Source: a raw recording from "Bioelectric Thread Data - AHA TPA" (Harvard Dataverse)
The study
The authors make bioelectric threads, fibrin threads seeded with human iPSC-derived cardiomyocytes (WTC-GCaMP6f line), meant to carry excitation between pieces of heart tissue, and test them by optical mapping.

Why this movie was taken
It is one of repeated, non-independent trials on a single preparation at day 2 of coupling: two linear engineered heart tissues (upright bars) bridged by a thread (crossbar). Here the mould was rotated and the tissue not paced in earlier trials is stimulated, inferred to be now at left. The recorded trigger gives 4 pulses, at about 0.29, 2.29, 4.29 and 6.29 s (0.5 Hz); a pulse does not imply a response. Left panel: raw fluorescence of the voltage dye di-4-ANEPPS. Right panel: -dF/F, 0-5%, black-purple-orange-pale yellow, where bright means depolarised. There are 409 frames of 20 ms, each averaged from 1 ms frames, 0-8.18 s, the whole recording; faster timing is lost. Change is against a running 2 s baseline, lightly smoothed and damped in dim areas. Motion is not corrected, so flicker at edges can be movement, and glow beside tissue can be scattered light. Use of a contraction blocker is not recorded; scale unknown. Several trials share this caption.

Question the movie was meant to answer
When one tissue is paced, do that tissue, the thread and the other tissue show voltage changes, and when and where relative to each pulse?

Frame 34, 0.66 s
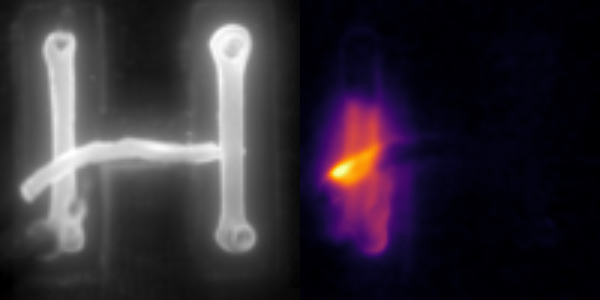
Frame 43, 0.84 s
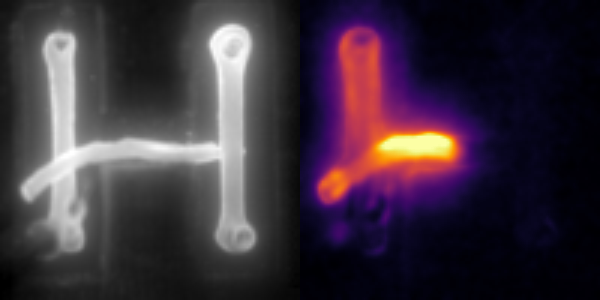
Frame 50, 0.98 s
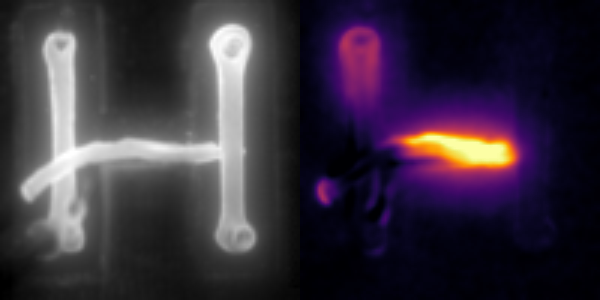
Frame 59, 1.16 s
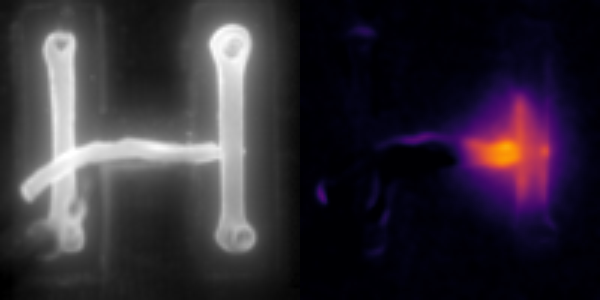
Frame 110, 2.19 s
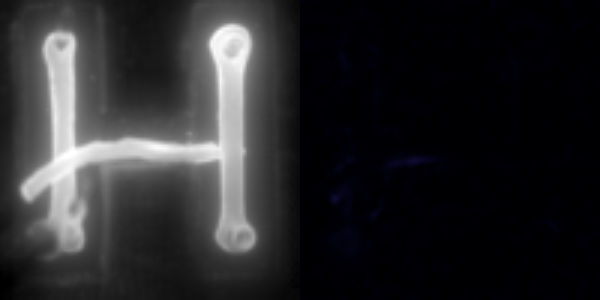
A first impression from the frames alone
The large muscle excites the thin thread no faster than the thread excites the muscle. Seen: in every beat, muscle on both sides of the crossing fires while most of the overlying thread is still dim. The thread is then recruited across the tissue width within a few frames. My notes estimate a lag of nearly 0.1 s here, against about 0.06 s between front arrival and response at the right tissue. Established: a large source driving a small sink is normally the easy direction, and a thin strand driving a large mass the hard one. Inference: the order of delays suggests the crossing is limited by contact quality (few gap junctions, fibrin or a poorly excitable layer between the two) rather than by source-sink load. The right contact may be better coupled, or part of its wait may be a hidden stretch of thread. The muscle under the thread cannot be seen, so its firing time is interpolated.

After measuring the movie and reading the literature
Thread crossing is late and drops a beat
Where a cell-seeded thread lies over heart tissue it fires late, but the size of the lag depends on where it is measured, the two contacts give opposite answers about which direction is easier, and at fast pacing the lag grew until the thread missed one beat that the tissue below still conducted.

First, what failed. The decisive test of the reader's inference is one contact used in both directions, and it came out mixed. At the crossing, muscle-to-thread take-off is 73 ms after interpolated muscle (12 of 12 beats within 67-76), while thread-to-muscle in 038 is 114-128 ms at the first visible muscle, or 82-105 ms when extrapolated under the thread (4 of 4). Using mid-thread instead (135 ms) would reverse the order. At the butt contact muscle-to-thread is 72-95 ms in 038 against 55 ms for thread-to-muscle (12 beats), which favours the reader. My earlier statement that a fixed contact patch explained both approach directions in 034 mixed beats at different intervals, and 038 goes against it.

What is seen. The paced left tissue fires from below, the wave passes beneath the thread, and the thread lights late in 12 of 12 beats of 049, 050 and 051. It starts at the upper, downstream edge, 30 +/- 4 ms after nearby muscle, and spreads down its own width against the muscle wave, so the lower edge is 181 +/- 5 ms behind lower muscle. The reader's 0.1 s is one value in that range; the right-hand 0.06 s is confirmed (55 +/- 4 ms). Motion and raw-signal checks are clean, but signals overlap in projection and frames average 20 ms, so local delays carry perhaps 20 ms of doubt, comparable with the crossing asymmetry.

The strongest fact about the junction comes from 057 at 1.5 Hz. The interval from upper muscle to thread lengthens 184 to 234 ms over six beats, the next beat is absent from the thread while muscle conducts, and intervals restart at 112 and lengthen to 220 ms. Muscle transit does not grow (222-252 ms), so the variable step is muscle to thread. This is one drop in 11 measured beats, one movie, one preparation. Muscle signal also falls slightly before the drop, so a weakening source is not excluded, nor is slow thread recovery.

Inference: a weak, decremental junction. Untested: whether gap junctions, load or refractoriness make it weak. The order of delays in this movie cannot decide this, because it compares two different contacts.

Growing delay and Wenckebach periods are known at native junctions (PMC10154624) and Wenckebach-like coupling in grafts (PMC12477673). The record mentions neither, and no paper was found. Deciding tests: 1 ms frames, matched rates in both directions, more preparations, connexin-43 staining.

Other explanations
1. Reader's reading, contact quality rather than load: about 25% as an exclusion of load. Supported in direction at the butt contact, opposed at the crossing by take-off times; it compared two different contacts.
2. Source-sink load sets the order: about 25%. Crossing fits, butt contact does not.
3. Hidden slow muscle explains all the lag: about 5%. In the dropped beat the muscle wave runs at about 12.8 ms/px in the crossing against 7.5 below and 9.4 above, adding perhaps 40-50 ms at 1.5 Hz. It does not explain the beat-to-beat growth. Some of that muscle signal at thread pixels may be scattered glow.
4. Muscle below excites thread, which excites muscle above: under 3%; upper muscle fires before the thread and in the beat when thread is silent.
5. Weakening of the driving muscle, or refractory thread, causes the drop: not excluded. Muscle signal falls 1.80 to 1.61% over the run before the drop and is 2.08% after it, though the running baseline and thread glow also affect this value.
6. Processing artefact. Side projection and glow add the two signals and can move local times by perhaps 20 ms; 20 ms averaging and the 5% clip blur upstrokes. This could produce the small crossing asymmetry, but not the dropped beat or the opposite sweep across the thread.

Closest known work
Nearest: PMC10154624 (passages opened). Same dye; a step delay over 40 ms between atrium and AV node that grows with rapid pacing toward Wenckebach periods; Purkinje-ventricular delays of 3-8 ms from double upstrokes. Differs: native rabbit heart.
PMC12477673 (passages opened): engineered tissues put into rabbit heart, coupling delay 89 +/- 50 ms, Wenckebach-like lengthening in at least one preparation. Differs: calcium signal, acute, no functional gap junctions detected, field coupling proposed.
PMC12089142 (passages opened): model sets muscle-to-Purkinje delay (1-3 ms) shorter than Purkinje-to-muscle (5-8 ms), after Tan 1989. Differs: native geometry and shorter times.
PMC6004416 and PMC6864514 (search results only): cardiomyocytes on fibrin microthreads; source-sink mismatch in engineered pacemaker tissue.
Left as new: the same behaviour optically at a thread-tissue contact in a human engineered preparation, one dropped beat in one preparation.

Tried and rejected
Withdrawn: a fixed contact point at y43 with equal delay for both approach directions. It compared 4 beats from above (44-53 ms, intervals about 1.5-1.8 s) with 2 from below after long pauses (40-45 ms, 2.7-3.2 s). The 038 beats from below at 2 s give 93-105 ms from y43, against it. Near-equal values for beats at similar intervals are reached at y41 (62-72 ms from above, 72-84 ms from below in 038), a location chosen after the fact; pause beats then give 19-24 ms and premature beats 103-123 ms. So rate and position are not separable here.

Also rejected: half-maximum times alone near the crossing, because the signals add; two-template fits, which swap labels at the upper edge; a too-narrow fit window for two premature 034 beats (redone); one direct muscle pick of 70 ms in 034. In the dropped beat, thread delays listed in checks are meaningless, since there is no thread upstroke. At a second thread site (56,14) the lengthening is not strictly monotone (86, 94, 90, 104, 118, 136 ms).

Not possible here: unaveraged 1 ms frames, staining, a second preparation.

